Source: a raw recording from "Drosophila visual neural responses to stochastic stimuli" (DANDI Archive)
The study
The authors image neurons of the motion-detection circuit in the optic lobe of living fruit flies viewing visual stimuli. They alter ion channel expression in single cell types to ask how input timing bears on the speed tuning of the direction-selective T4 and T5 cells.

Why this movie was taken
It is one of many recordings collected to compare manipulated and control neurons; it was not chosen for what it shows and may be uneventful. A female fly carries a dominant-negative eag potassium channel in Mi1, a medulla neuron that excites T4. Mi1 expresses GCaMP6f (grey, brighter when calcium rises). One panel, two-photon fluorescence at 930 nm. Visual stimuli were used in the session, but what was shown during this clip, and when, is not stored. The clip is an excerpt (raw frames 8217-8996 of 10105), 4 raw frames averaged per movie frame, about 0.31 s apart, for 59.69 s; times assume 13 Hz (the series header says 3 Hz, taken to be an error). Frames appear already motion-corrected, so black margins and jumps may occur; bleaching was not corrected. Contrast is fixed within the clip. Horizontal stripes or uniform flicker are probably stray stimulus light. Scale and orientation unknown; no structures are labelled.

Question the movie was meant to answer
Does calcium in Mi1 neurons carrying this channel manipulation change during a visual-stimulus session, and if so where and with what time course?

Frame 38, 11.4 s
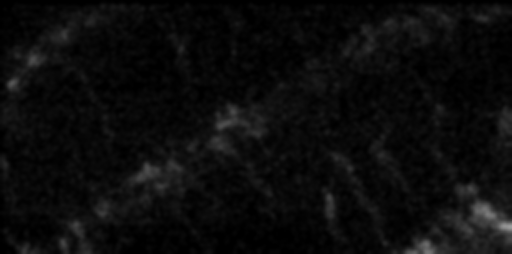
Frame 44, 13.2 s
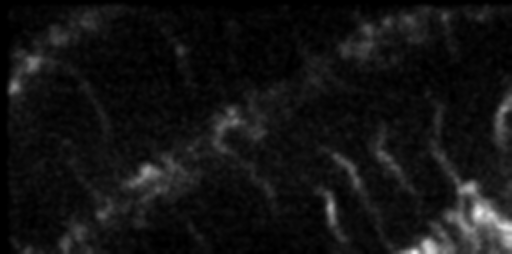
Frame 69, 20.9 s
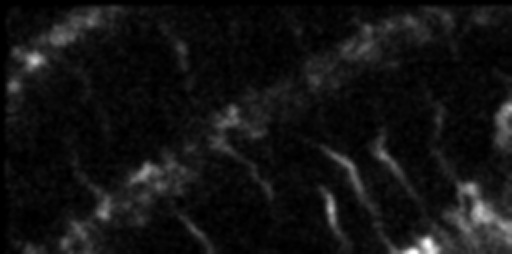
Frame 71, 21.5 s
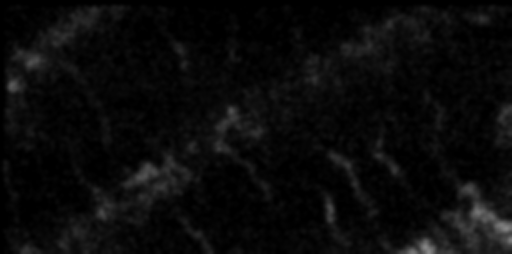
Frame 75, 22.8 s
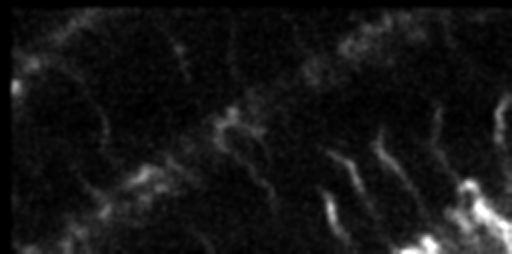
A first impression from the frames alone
The field-wide dips and rebounds may be locked to the ten-second cycle. The notes treat the shared dips and peaks as movement interrupting the rhythm, but many fall at similar phases. Troughs follow the handover to the second band at about 1.5, 11.4-11.7, 21.5 and 51.1 s. Shared or mass-led peaks follow at about 13.2, 22.8, 32.6, 42.2-42.5 and 52.6 s, roughly 1.5-2 s after each handover. Either each stimulus change evokes a stereotyped brain or retinal movement, or Mi1 calcium falls below its later off-phase level and then rebounds. Both readings change the summary: movement would be a cycle-locked confound, and an undershoot with rebound would be a response component that a repolarisation defect could plausibly alter. The times are seen in frames; the locking and its causes are inference from five or six cycles, and some peaks (37.5 and 54.5 s) fall elsewhere.

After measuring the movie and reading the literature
Shared calcium dips follow random flicker, not cycle
The field-wide dips are real, but most coincide with random darkening of the visual stimulus, which can be read from stray light in the picture and which comes with matching dips in two other flies, so they are best explained as ordinary visual responses; the claimed ten-second lock and rebound are not established.

What is missing comes first: the stimulus file, the full recording, a calcium-insensitive marker and a depth measure were not available, so cause is inferred from timing.

Mi1 is an ON cell: its calcium should rise when the screen brightens and fall when it darkens. The first reader saw shared dips and recoveries and proposed a lock to the ten-second alternation, through movement or through undershoot and rebound.

The dips are real: at 1.5, 11.4 and 21.5 s the mass, neurites and upper band drop to about a quarter to a half of their usual brightness, though the second band does not. But only 5 of 18 troughs follow a handover by 0.4-0.9 s, the overall fold is at chance (p = 0.54) and the rebound is not significant. The trough alone is marginal or nominal depending on the trace.

A better clock lies in the dark pixels. They vary together along scan rows but not across distant rows in 6 of 6 movies, as light changing during the scan would. This light varies 2.3-2.9 times more in unstriped periods. At 12 of 15 dips it falls too.

The strongest test is across flies. The same light sequence occurs in a control and in a GluClRNAi fly (r = 0.54 and 0.73). At those alignments, 10 of 15 and 8 of 12 dips are matched, more than shifted data give (fractions 0.005 and below). Shifting by whole cycles, which keeps the phase, largely removes the match, so phase alone does not explain it. Stray light from the other two flies alone predicts 44% of this fly's fast signal in held-out data. Separate brains are unlikely to move in step, and dips in the control mean the eag manipulation is not needed.

The rebounds are less secure: peaks match in 8 of 15 in the GluClRNAi fly but only 6 of 17 in the control (p = 0.19), which shows little at 13.2, 22.8 and 42.3 s.

The apparent lock probably comes from dark moments after a few switches of one sequence: four of five other movies, including the same fly at another time, lack the trough.

Other measurements against: 15983170 shows no light-calcium coupling, fast calcium variance does not rise with light variance here or in the control, and about 42% of fast variance is unexplained.

Averaging four frames to 0.31 s aliases fast flicker and can turn it into slower-looking dips and rebounds, so their shape and delay should not be read as Mi1 kinetics. The 60-s excerpt holds only six switches, which favours a chance lock. One plane cannot exclude depth motion. Averaging cannot create agreement between flies.

Mi1 following stochastic flicker is known (PMC6823504); the source paper could not be opened.

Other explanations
Cycle-locked movement or defocus (about 4% as main cause of the dips): margin-shift speed at dips is 1.06 vs 1.10 overall; foreground correlates -0.22 to 0.08 with shifts. Pattern correlation falls at dips (0.70 vs 0.79 overall) and so does the fine-structure ratio (0.91 vs 0.96), which points weakly towards defocus; the 20 dimmest frames, an overlapping set, fall equally (0.69), so dimming alone may explain it. Matching dips in other flies argue against it. Depth was not measured.

Cycle-locked undershoot and rebound (about 5%): nominal trough here and in the control with the same sequence; absent in 4 of 5 other movies. The stray light is itself low at 1.5, 11.5, 21.5 and 51.1 s (-1.5 to -2.5).

eag-specific effect needed (about 1%): 10 of 15 dips match in a control. Subtle size or timing effects of eag were not tested.

Additive stray light producing the dips (under 2%): see the magnitudes above.

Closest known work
Nearest, PMC6823504 (opened in passages): Mi1 under full-field binary stochastic flicker at 60 or 120 Hz, imaged at about 13 Hz, with scan-row timing used to extract filters and mild stimulus bleed-through subtracted. Same: cell type, imaging rate, stimulus class, bleed-through. Differs: ArcLight and iGluSnFR rather than GCaMP6f; no eag manipulation. Left as new: only that stray light aligns the missing stimulus between these deposited recordings, a practical point.

PMC10256145 (opened in passages): Mi1 GCaMP6f responses with varied surround contrast; describes Matulis et al. 2020 as full-field stochastic binary noise switching between low and high contrast, which resembles the two light-variance states here. PMC7003801 itself could not be opened.

PMC8725177: could not be opened.

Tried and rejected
Cycle folding with within-cycle rotation. Movement from margin shifts, registration and pattern correlation. Splitting frames into gain and offset: the two trade off (r -0.84 in striped periods), so not used. Repeat of the light each cycle: autocorrelation near 10 s about zero. Common sequences in the other clips: none convincing; 15983247 with 15982277 reached 0.37 and was not pursued. Stray light in the control predicts this foreground mainly at lag 0 (0.54, then 0.15), without the clear one-frame delay seen with its own (0.48, 0.48), so delay was not used as proof of direction.

